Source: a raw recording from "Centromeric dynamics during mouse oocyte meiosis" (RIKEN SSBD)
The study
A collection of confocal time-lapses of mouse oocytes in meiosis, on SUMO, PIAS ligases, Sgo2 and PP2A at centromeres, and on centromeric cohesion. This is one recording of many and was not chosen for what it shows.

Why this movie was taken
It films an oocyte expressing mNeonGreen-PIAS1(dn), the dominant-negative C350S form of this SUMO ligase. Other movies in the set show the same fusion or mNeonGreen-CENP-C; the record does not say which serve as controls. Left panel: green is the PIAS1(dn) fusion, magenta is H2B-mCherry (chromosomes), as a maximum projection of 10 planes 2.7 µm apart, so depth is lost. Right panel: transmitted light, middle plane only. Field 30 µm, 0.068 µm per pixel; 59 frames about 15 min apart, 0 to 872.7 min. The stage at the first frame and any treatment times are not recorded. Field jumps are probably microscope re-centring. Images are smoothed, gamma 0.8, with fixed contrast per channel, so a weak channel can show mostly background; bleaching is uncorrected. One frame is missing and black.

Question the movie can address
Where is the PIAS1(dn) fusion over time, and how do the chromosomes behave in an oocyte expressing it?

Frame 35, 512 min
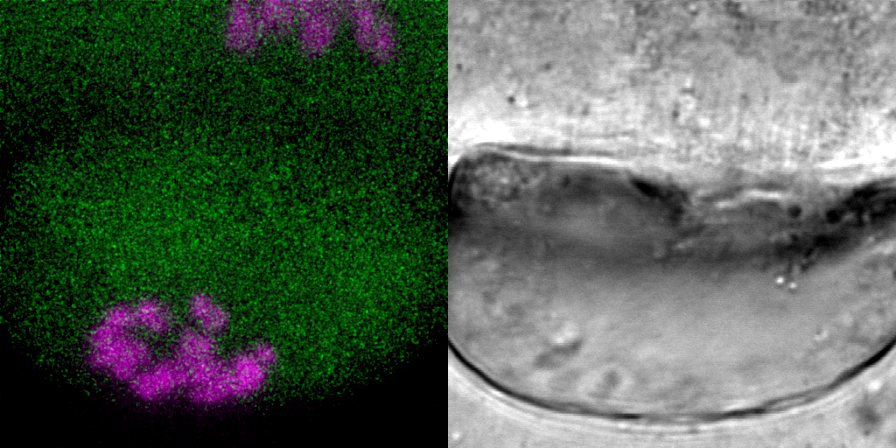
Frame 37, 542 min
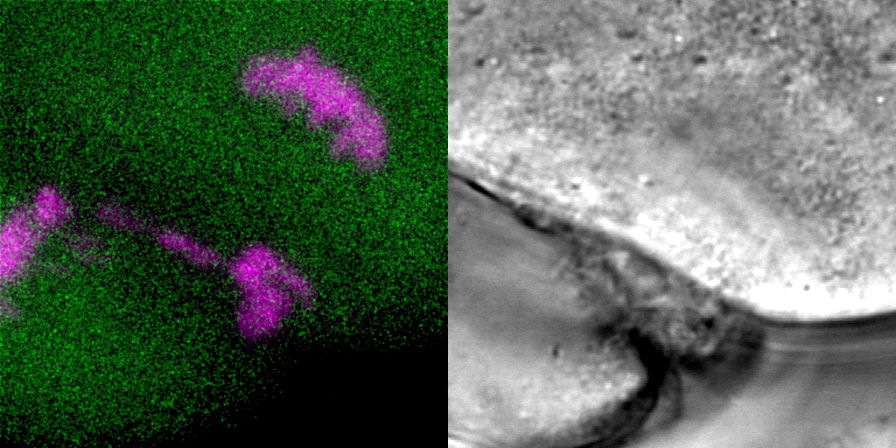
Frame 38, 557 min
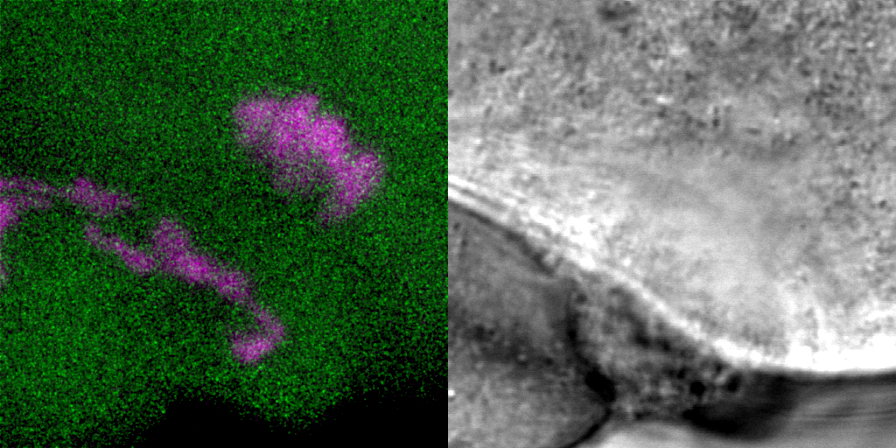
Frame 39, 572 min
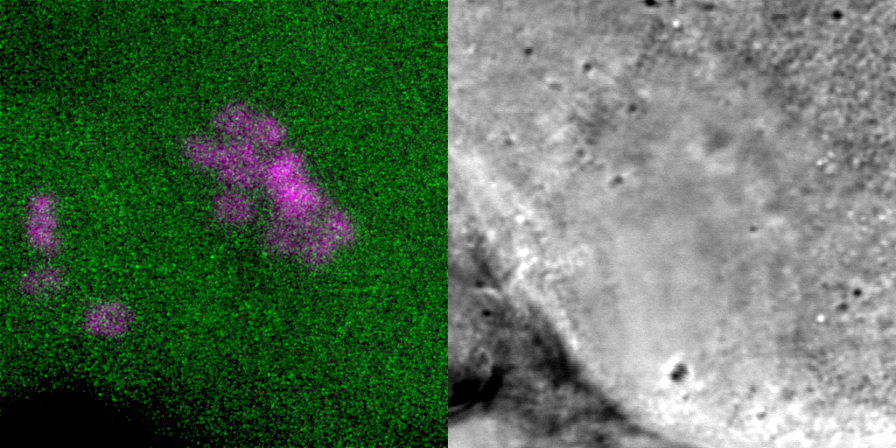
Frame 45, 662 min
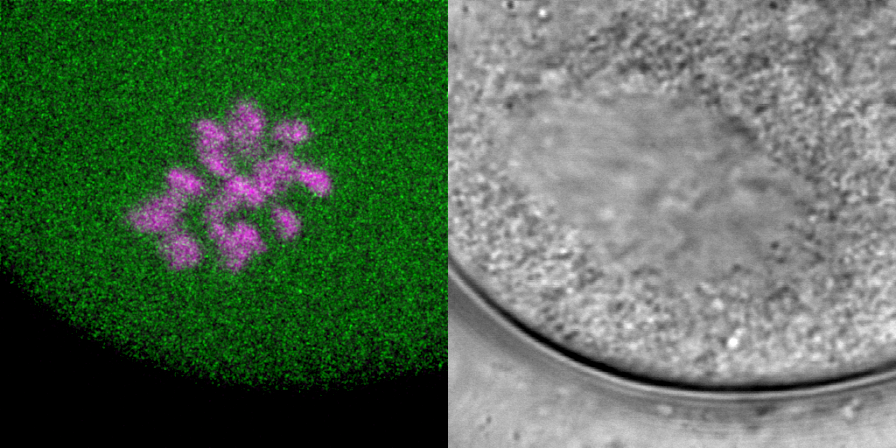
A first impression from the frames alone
The polar body disperses its chromatin and draws it into a chain within an hour of anaphase I. Seen: at 512 min the polar body holds its chromosomes as one rosette near its outer cortex. By 542 min they form two masses joined by a thin interrupted strand along the oocyte interface, and by 557 min a knotted chain about 14 µm long. A granular wedge forms beside the smoother lobe over the same period. Earlier notes: in a CENP-C oocyte of the set, the partly visible polar body set stayed compact for over an hour and a half. Inference: fragmentation, squeezing between oocyte and zona, or leftover spindle or midbody microtubules could pull it. The strand appears only after the sets were cleanly apart, which argues against an ordinary lagging bridge. One cell cannot link this to PIAS1(dn).

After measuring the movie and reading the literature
Polar body chromosomes scatter in one oocyte
In one of five dividing mouse oocytes the chromosomes discarded into the first polar body went from one tight rosette to scattered pieces within 15 minutes and then to a thin chain beside the oocyte; why is untested.

First, what cannot be said. The chain is seen in 1 of 5 dividing oocytes, and in the other four most of the polar body leaves view. Microtubules and membrane are unmarked, so cause is untested, and so is any link to PIAS1(dn).

When a mouse oocyte finishes meiosis I, half of its chromosomes go into a small polar body. The kept half enters meiosis II directly: its dyads briefly scatter, then gather on a new spindle. The first reader saw the discarded half become a chain, and that is real.

The two sets are apart by 497 min. At 512 min the polar body set is one rosette 13 µm across. At 527 min it is in several pieces over at least 19.6 µm, with about 93% of its H2B signal still in view. The pieces then line up along the oocyte interface; at 557 min one thread is 15.3 µm long and about 1.5 µm wide. Scattering comes first, the chain second. The maximum projection hides depth and could merge pieces lying at different depths into an apparent chain, so its continuity is not proven. It cannot make a 13 µm set look over 19 µm wide. The transmitted image is one plane, so chromatin cannot be placed inside the wedge or lobe with certainty.

The oocyte's own set gives a comparison. It stays compact until 557 min, spreads to 18.2 µm at 587 min, and regathers. Oocyte sets in L31, L9 and L21 also spread, to 19-29 µm (4 of 5; L18 unclear), and in L31 through an arc. Such a width is therefore ordinary just after meiosis I, and the favoured reading is that polar body dyads loosen likewise and are then stretched by a small, lobed cell.

Several results go against it. In the main movie the polar body set scatters about an hour before the oocyte set. In L21 and L31 the order is reversed: the polar body set, clipped by the edge, is still one piece when the oocyte set is spread. In L18 the probable polar body set stays compact for about 135 min, though which set is which earlier is unclear. The scattered set is thinner than any oocyte set in the same cell, and no regathering is seen. Polar body decay with passive stretching is thus a close rival, helped by the lobing and granular wedge.

The source paper was not found. The nearest paper opened, PMC5430445, follows first polar body degradation live after activation, without this sequence in the passages read. What remains is one well-measured event, of modest interest.

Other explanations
1. Early polar body breakdown or mechanical deformation (lobing, folding, squeezing against the zona), 35%. For: lobe, folds and granular wedge in frames 36-38; other polar body sets stay compact. Against: the chromatin stays condensed and the main lobe stays green. Not separable from the favoured reading without a membrane marker.
2. Pull by midzone or midbody microtubules, 10%. For: the strand lies at the interface. Against: it runs along the interface, not across it; no microtubule marker.
3. Rotation or projection of a compact set, under 3%: a 13 µm set cannot project to over 19 µm.
4. Lagging chromosome bridge, under 5%: the frame-35 set is separate and nothing joins it to the oocyte set.
5. A PIAS1(dn) or cohesion effect: cannot be tested; perhaps 10%, overlapping the others. One chain, no centromere marker in these oocytes, sisters not resolved.
6. Phototoxicity or culture hastening polar body decay: possible, untested.

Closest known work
Nearest: PMC5430445 (opened by find words): time-lapse of mouse eggs scoring first polar body degradation after activation. Same: first polar body breakdown followed live. Differs: after metaphase II activation, and the passages read do not describe polar body chromatin. What is left as new is the sequence rosette, scattered pieces, chain within an hour of anaphase I, in one cell.
PMC2746308 (opened by find words): nocodazole scatters metaphase II chromosomes to the egg cortex. Same: scattered chromosomes by a cortex. Differs: in the egg, drug-induced.
PMC4418673 (opened by find words): direct entry to meiosis II, and decondensation after nicotinamide or flavopiridol. Same window; differs: decondensation, not scattering.
PMC3179692 (opened): no matches for first polar body or scattering.
PMC8013787 (opened by find words): centromeric cohesion; nothing on this in the passages read.
Only openly licensed papers were searched, so older polar body literature may already hold this.

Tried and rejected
Rotation or projection (rejected on span). Threshold dependence (span stable apart from frame 38 at 1.2x). Saturation and repeated frames (negligible and none). Loss from the field as the cause of dispersal (about 93% of signal kept at frame 36). Anaphase bridge (no connection at frame 35). Polar body always first (contradicted in L21 and L31). L18 as a clean control (weakened: set identity before frame 50 unclear). PIAS1(dn) specificity (not testable). A check failed on a missing module. Segmentation rows mixing objects (L9 frame 32, L18 frame 42) were not used.

